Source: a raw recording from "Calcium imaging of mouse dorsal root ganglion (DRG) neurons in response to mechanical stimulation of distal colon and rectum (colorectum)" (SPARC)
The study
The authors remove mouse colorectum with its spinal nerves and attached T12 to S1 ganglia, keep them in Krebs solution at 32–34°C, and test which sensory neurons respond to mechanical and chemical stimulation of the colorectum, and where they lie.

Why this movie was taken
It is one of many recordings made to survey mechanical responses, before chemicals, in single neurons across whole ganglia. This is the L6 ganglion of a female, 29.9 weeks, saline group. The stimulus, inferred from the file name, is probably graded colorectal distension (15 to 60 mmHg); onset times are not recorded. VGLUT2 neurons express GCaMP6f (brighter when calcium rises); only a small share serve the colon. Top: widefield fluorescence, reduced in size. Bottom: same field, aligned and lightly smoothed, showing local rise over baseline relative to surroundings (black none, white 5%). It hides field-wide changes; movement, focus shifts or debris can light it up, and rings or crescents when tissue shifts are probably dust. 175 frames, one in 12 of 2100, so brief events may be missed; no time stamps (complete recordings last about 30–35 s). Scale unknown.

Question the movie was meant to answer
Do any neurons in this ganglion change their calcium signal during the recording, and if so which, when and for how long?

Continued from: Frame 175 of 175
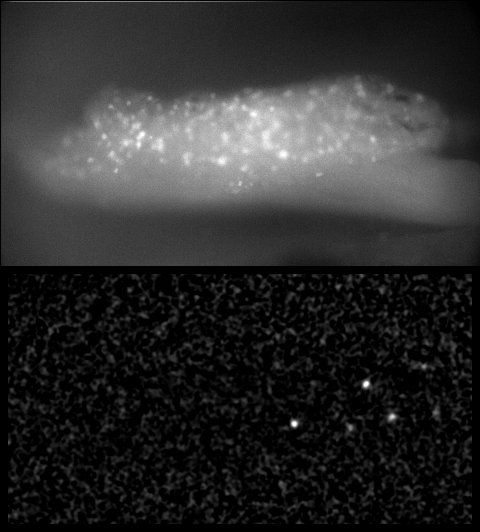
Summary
Each DRG soma reports activity from its distant ending: spikes invading the soma open calcium channels, GCaMP6f brightens, and the signal fades as pumps and buffers clear the calcium. In this L6 ganglion most visible somata stayed at rest (times assume about 0.19 s per frame). A dense-cluster neuron was active from about 4.5 to 18.5 s, dipped near 12–14 s and rebounded, then fired weakly at 20–22.5 s. A mid-ganglion cell near the upper margin was raised for about 3 s (5–8 s), then gave about ten brief, weaker bouts to the end. A different soma in the dense cluster fired at 27–30 s. A lower-margin cell beside a bright soma flickered near 21 s, was sustained from about 24 s, rose sharply near 27.5 s and stayed high. A deeper cell toward the clefts, weakly raised at 6–10 s, climbed from about 30 s and also stayed high.

Toward the clefts, about ten compact signals and some diffuse patches switched on together in four episodes: frames 29–50, 57–83, 89–113 and 121–147, each lasting about 4–5 s, the later onsets 6 s apart. Bright somata among them moved by no more than about a tenth of a pixel and did not refocus, too little to make these 3–15% rises. They are therefore probably calcium in neurons driven together, the patches being cells out of focus.

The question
Yes. Best supported are the dense-cluster neuron (frames 23–98, about 14 s, and 105–118), the upper-margin mid-ganglion cell (27–45, then brief bouts), the lower-margin mid-ganglion cell (sustained from about 125, strong 146–175) and the deeper cell (bright 163–175); the last two durations are minimum values. The second dense-cluster soma (143–156) and the crowded mid-ganglion soma (about 59–80, 90–113 and 121–149) are weaker. Several clefted-end cells, including the sharp lower-margin spot (from 30), are likely neurons, though some overlap and that spot's narrow shape keeps a doubt. The four episodes recur at the same times in a second recording of this ganglion with the same stimulus label. A related study from this kind of preparation used four 5 s distension steps of 15, 30, 45 and 60 mmHg (PMC6513768). The episodes are thus probably the steps, but onsets are not recorded, and without them or peripheral tracing no cell is proven to serve the colon.

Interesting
The clefted-end episodes may be a built-in record of the pressure steps. The area lit there was similar in the first two and grew in the third and fourth, as expected if higher pressure recruits more afferents. In the related study, high-threshold afferents clustered in the caudal part of L6 (PMC6513768); which end is caudal here is unknown. Confidence is moderate. Pressure recorded with the images, and the same run with the nerve cut, would test it.

The crowded mid-ganglion soma was nearly silent in the first episode, weak in the second and third, about twice as strong in the fourth, and dropped in between. That is how a high-threshold distension afferent should behave. Confidence is low to moderate, because the rises are only 2–4%. Repeated, shuffled steps should reproduce its threshold.

Not every cell followed the steps. The upper-margin cell fired strongly near the first onset and then in short bouts every 1–3 s through steps and gaps, with pauses of up to about 6 s, and two cells fired hardest from the end of the last step onward. Spontaneous activity, afterdischarge or input from skin or muscle are all possible. Gut contractions are a weaker candidate if this bath contained nifedipine, as in the related study. Full-rate traces before, during and after distension would separate these.

